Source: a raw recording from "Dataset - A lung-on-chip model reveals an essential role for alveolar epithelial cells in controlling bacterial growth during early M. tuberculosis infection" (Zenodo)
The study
The authors infect a lung-on-chip containing alveolar epithelial cells with M. tuberculosis and measure bacterial fluorescence over time from image stacks. Strain, treatment, host species, infected cell type and time since infection are not recorded for this file.

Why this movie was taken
It is one of many recordings collected to measure bacterial growth rates, not chosen for what it shows. Left: transmitted light, one z-plane (14 of 14 in frames 1-3, 13 in frames 4-8); small fixed rings, if seen, are probably membrane pores. Right: maximum projection of 14 planes 5 µm apart. Green: inferred fluorescent bacteria, single rods unresolved, halo is out-of-focus light. Magenta: second fluorescence channel, label unknown. 0.216 µm per pixel. Eight frames, inferred 4.5 h apart: frames 1-3 cover 0-9 h; after a gap of unknown length, frames 4-8 cover another 18 h. Focus, position and brightness can jump between frames 3 and 4. In frames 1-3 green lies at the end of the stack and may look too dim or blurred; frame 3 has a raised green background (artefact). Contrast is fixed over time; fluorescence is smoothed and background-subtracted, green gamma 0.75.

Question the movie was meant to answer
Does the amount of bacterial fluorescence at this site change over time, and if so, how?

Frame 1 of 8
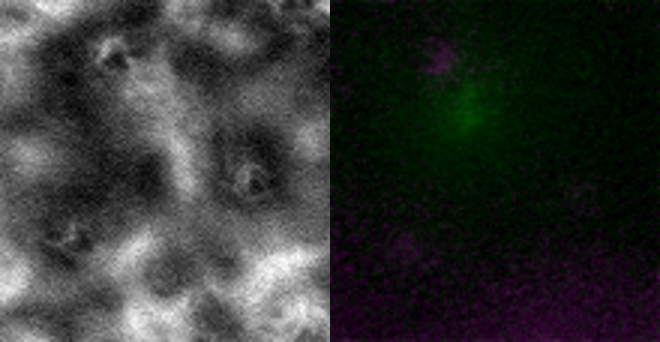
In this lung-on-chip, a porous membrane carries alveolar epithelium, usually with endothelium on its other face and sometimes with added macrophages. *M. tuberculosis* is phagocytosed by macrophages or enters epithelial cells, and it survives by blocking phagosome maturation or escaping into the cytosol. Its fate depends on the host cell and on surfactant: in a murine lung-on-chip, bacteria grew faster when surfactant was deficient (PMC10642369). In bulk the bacterium doubles in about 18–24 h, but rates differ widely between host cells, and some populations inside macrophages double in under 10 h (PMC13522540). The experiment uses total bacterial fluorescence as a proxy for bacterial number, although reporter expression and focus also affect it.

At the start, the site holds one small bacterial focus, a weak core with a blurred arm toward the nearest pore, in a broad halo. It could be a few bacilli or a small elongated cluster. Because it lies at the end of the stack, its dimness cannot be read as low burden. Transmitted light resolves no cell outlines, so whether the bacteria are intracellular is unknown. The second-channel signal does not outline a host cell around them: its patches lie at the small ring-like structures, probably membrane pores, the brightest about 13 µm from the bacteria, and may be material or autofluorescence there. A broader second-channel glow along the far edge of the field, away from the bacteria, is probably out-of-focus light from labelled material elsewhere. Growth cannot be judged yet.

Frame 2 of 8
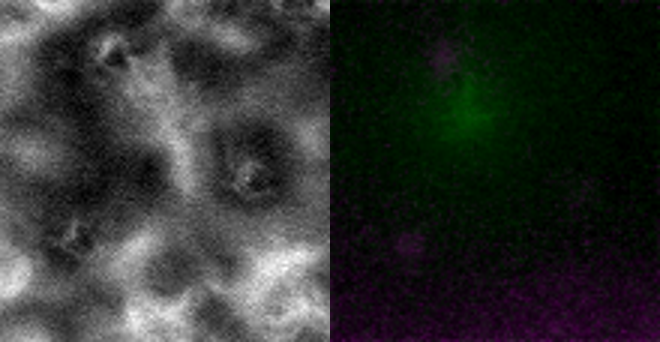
The bacteria stay put over this first 4.5 h. The single focus keeps its position relative to the pores to within about 1 µm, with no second focus nearby, so there is no sign of spread or of a host cell carrying them away. Their signal above the local background is about 30% higher, where a once-daily doubling would add only about 14%. Growth is therefore possible, but the bacteria lie at the end of the stack, where a small focal shift could change how much of their light is collected, so one step gives no rate. The arm toward the nearest pore was already present and persists. The core is less compact and now has a faint point on the side toward the pore to its right, an outline too blurred to be read as new bacilli.

The second-channel patches remain at the same rings, which supports material held at pores or autofluorescence there over a moving cell. The patch nearest the bacteria is a little weaker and another slightly clearer, changes too small to interpret. The surrounding transmitted-light texture is largely preserved, with no visible sign of gross tissue disruption.

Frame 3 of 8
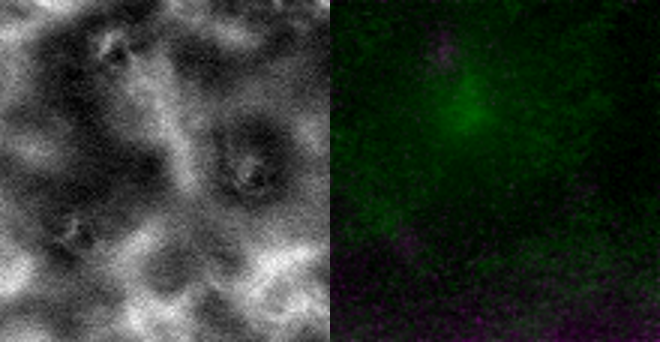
The bacteria remain one stationary focus through 9 h, and their signal is probably rising rather than flat. The bacterial channel has lifted across the whole field in this frame, a known artefact, so the brighter glow alone means little. Measured against its immediate surroundings, the focus gains only about 10–20% in this interval, no more than the patchy haze could produce. Since the start, however, it is up roughly 1.5-fold, give or take 0.2, against about 1.3-fold expected from one doubling per day. With the bacteria at the end of the stack this supports growth but sets no rate. The diffuse haze elsewhere is not spreading infection, since it forms no second compact focus.

The arm toward the nearest pore and the point on the core's other side are still there, which makes it more likely that the bacilli form an elongated, bent group, although blur could repeat the same shape. Staying put for 9 h fits a sessile host cell or attached extracellular bacilli; a motile macrophage would probably have shifted them. The second-channel patch nearest the bacteria persists and the tissue texture is essentially unchanged.

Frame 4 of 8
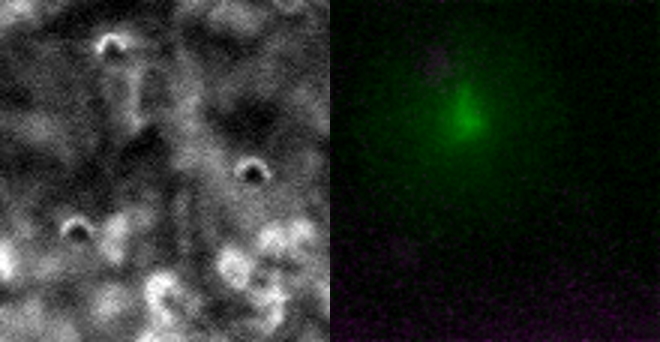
The bacteria are still at the same site after the unrecorded gap, and they now show as a brighter, more compact group with a clearer arm toward the nearest pore and a short point on the other side of the core, giving a hooked outline. They lie 2–3 µm further from the nearest ring than before, but their distance from the second-channel patch there is unchanged, so this is an optical offset from refocusing rather than migration. Core and arm together span roughly 10 µm, longer than the 2–4 µm typical of one bacillus. This favours several bacilli in a small elongated cluster, and makes the arm seen earlier more likely to be real than a product of blur. Replication during the gap could have contributed to the nearly two-fold brighter signal, but better focus alone could sharpen and brighten the group, so no growth rate can be taken from this step.

The sharper pores confirm the focal change. With it, a thin, bright, bent strand appears in transmitted light along the arm and core; it could be the bacterial clump itself or host material around it. Refocusing may also explain the bright, rounded bodies now visible away from the bacteria; they could be rounded cells or debris, but they do not establish cell death. Second-channel signal remains faintly at the pore nearest the bacteria, with no sign of a labelled host cell around them.

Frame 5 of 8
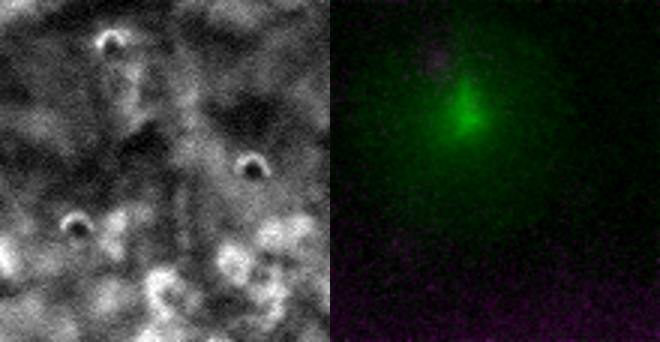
The bacterial group now gives about 30% more signal than 4.5 h earlier, without spreading: core and surrounding halo rise by nearly the same fraction and the hooked shape is preserved. This is the first well-focused step that shows accumulation. Unlike in frame 3, the far side of the field stays dark, so a uniform background lift does not explain it; refocusing would redistribute light between core and halo, and the pores stay about equally sharp. At one doubling per day, replication would add only about 14%, so the bacilli are either growing faster than that or making more reporter per cell. One step cannot settle this.

The group and pores make the same roughly 1 µm shift, so the bacteria have not migrated. The bent strand over the bacteria in transmitted light is slightly broader. The bright rounded bodies keep their shapes and their places relative to the pores, which suggests attached cells or debris rather than crawling macrophages. Second-channel signal persists at the nearest pore, without surrounding the bacteria.

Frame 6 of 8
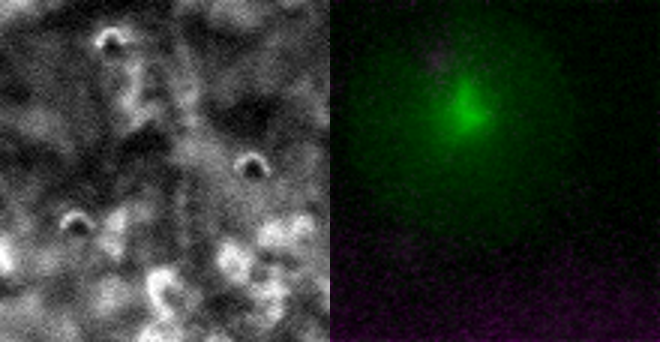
The bacterial group gains signal for a second consecutive interval, by about 24%, which strengthens the case for growth in place at a pace faster than one doubling a day. Both the arm and the core are brighter and the halo rises with them, while the pores stay put and look nearly as sharp, so a large focal shift is unlikely. The gain is shared along the group, as expected if several bacilli are elongating and dividing where they lie. Rising reporter expression per bacillus would look much the same, and a brighter halo follows from a brighter source, so it does not show bacteria dispersing.

The group keeps the hooked outline it had when it came into better focus; the pointed side of the core is more conspicuous and the core a little wider. Bacilli may have been added or displaced there, since mycobacterial daughters often stay together and push against one another, but a slight change in focus could also strengthen this edge. The bent strand over the bacteria in transmitted light has broadened again, by about a third in bright area, and follows the same bend.

The rounded bodies barely change, and second-channel signal stays at the nearest pore, so no labelled cell is seen engaging the bacteria.

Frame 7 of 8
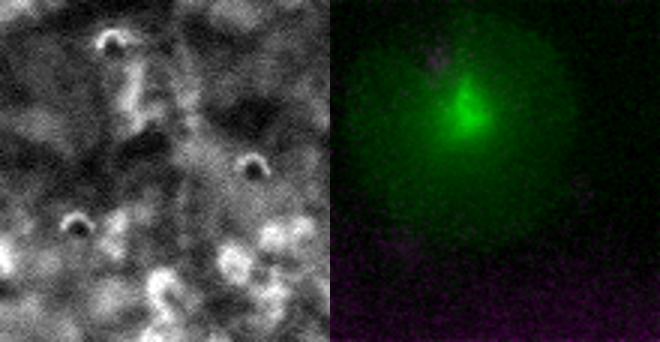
The bacterial group gains signal for a third interval in a row, again by about 30%, so accumulation at this site now looks like a trend. The hooked shape persists, and signal increasingly fills the space between the arm and the pointed edge, from a little under half to about 60% of the core's brightness. That makes a transient focal effect less likely and fits bacilli packing together as they grow, though blurred light from brighter neighbours adds to it. Each gain exceeds the roughly 14% expected from once-daily doubling. Better focus is a poor explanation, since the pores are no sharper and the halo rises as fast as the core. Either the bacilli double in about half a day, as some populations inside macrophages do (PMC13522540), or reporter expression per cell is rising too.

The bright, bent structure in transmitted light overlaps the bacteria, repeats their hook and has grown again. This agreement makes the bacterial clump itself likelier, but host material around it would have a similar outline; one plane cannot tell which, nor whether the bacilli are intracellular.

The rounded bodies are nearly unchanged. Faint second-channel patches lie near all three pores, supporting pore-associated material or autofluorescence over a responding host cell.

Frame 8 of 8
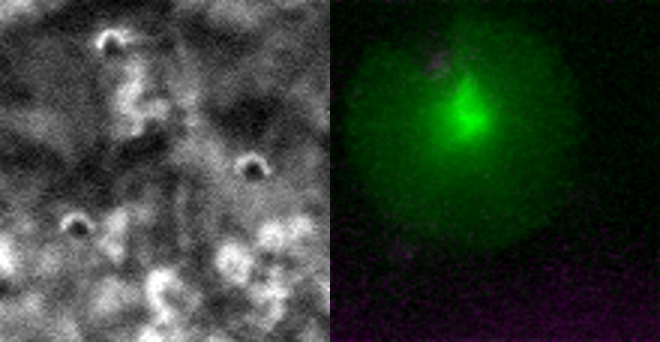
The bacterial group gains signal for a fourth interval in a row, by about 30%, without moving or seeding a second focus. The core is brighter and broader, and the gap between arm and pointed edge has filled a little further, though it is still dimmer than either, while the pores stay equally sharp. This fits bacilli multiplying and packing together in place. The halo brightens but keeps almost the same outer edge, about 27 µm from the core, as expected of out-of-focus light from a stronger source.

The bent transmitted-light structure over the bacteria is thicker and more lobed, about twice the bright area it had 18 h earlier, while the rounded bodies have not grown. Because it widens as the bacteria brighten and shares their hooked outline, it is probably the growing clump, though swelling host material around it remains possible.

The rounded bodies persist and the second-channel patch at the nearest pore remains, so no clear host response is visible.

Bacterial fluorescence therefore rises about 2.8-fold over these last 18 h, equivalent to one doubling in roughly 12 h, when daily doubling would predict about 1.7-fold. Replication is the likely main cause, but reporter expression could contribute; the first 9 h also point upward without giving a reliable rate.

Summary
*M. tuberculosis* is a slow grower, doubling in about 18–24 h in bulk, though some populations inside macrophages double in under 10 h (PMC13522540). It can multiply inside host cells or outside them. In this lung-on-chip, one bacterial group stayed at the same site throughout. During 0–9 h (frames 1–3) it appeared as a weak, blurred focus that already had an arm toward the nearest pore, and its signal probably rose. After the unrecorded gap, frame 4 showed a brighter, hooked group about 10 µm long, probably several bacilli. Over the next 18 h (frames 4–8), the group gained about 24–32% at every 4.5 h step while remaining anchored relative to the pores. Its core broadened and the gap between the arm and the pointed edge partly filled, as expected if daughter bacilli stay attached and pack together. The halo brightened around the stronger source, and no second focus appeared. Nearby rounded bodies barely changed, and no labelled cell engaged the bacteria. Whether the group lies inside a host cell remains unknown.

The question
Yes. Bacterial fluorescence rises about 2.8-fold over the last 18 h (2.8–3.1-fold depending on how much halo is included), at a nearly constant fractional rate equivalent to doubling every 11–12 h. The pores stay equally sharp, the halo rises at least as fast as the core, and the dark background does not rise, so focus or a background lift does not explain it. Three neighbouring bacterial sites rise 2.5–3.0-fold over the same frames, so this site is typical. The rate beats once-daily doubling (1.7-fold), so either the bacilli are growing fast or reporter expression per bacillus is also increasing; the movie cannot separate these. Frames 1–3 suggest a rise of roughly 1.5-fold over 9 h, and the other sites also rise (1.3–1.6-fold), but the end-of-stack focus and the raised background in frame 3 make that rate unreliable. The step from frame 3 to 4 mixes an unknown time with a focal change. Values come from a smoothed maximum projection with the display gamma undone, so summed raw stacks would give the firm doubling time.

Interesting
1. The bacteria grow as a cohesive, hooked group. The arm is present from frame 1 and the corner from frame 2, so the shape predates the measured growth and was then thickened and partly filled. This could reflect cording, which occurs in both macrophages and epithelial cells in lung-on-chips (PMC10642369), or confinement by a host compartment. Confidence is moderate for cohesion, low for cause. Higher-resolution imaging with a host-membrane or phagosome marker would test it.

2. The bent transmitted-light structure over the bacteria is already present as a thin strand in frame 4 and about doubles in bright area by frame 8, while the rounded bodies do not grow. It repeats the fluorescent hook to within about 1 µm, so it is probably the clump, with a locally responding host cell as the alternative. Confidence is moderate for the growth, low to moderate for the identity, as this is one plane. Full transmitted-light stacks with membrane and death dyes would separate them.

3. The second-channel patches sit to the same side of all three pores, about 1–3 µm away in frames 1–3 and mostly 3–5 µm after the refocus, so they are probably pore signal seen with a focus-dependent offset, rather than cells. A broader second-channel glow along the far edge of the field probably comes from labelled material outside the focus or the crop. Confidence is moderate. Registration beads and an uninfected, unlabelled chip would test this.

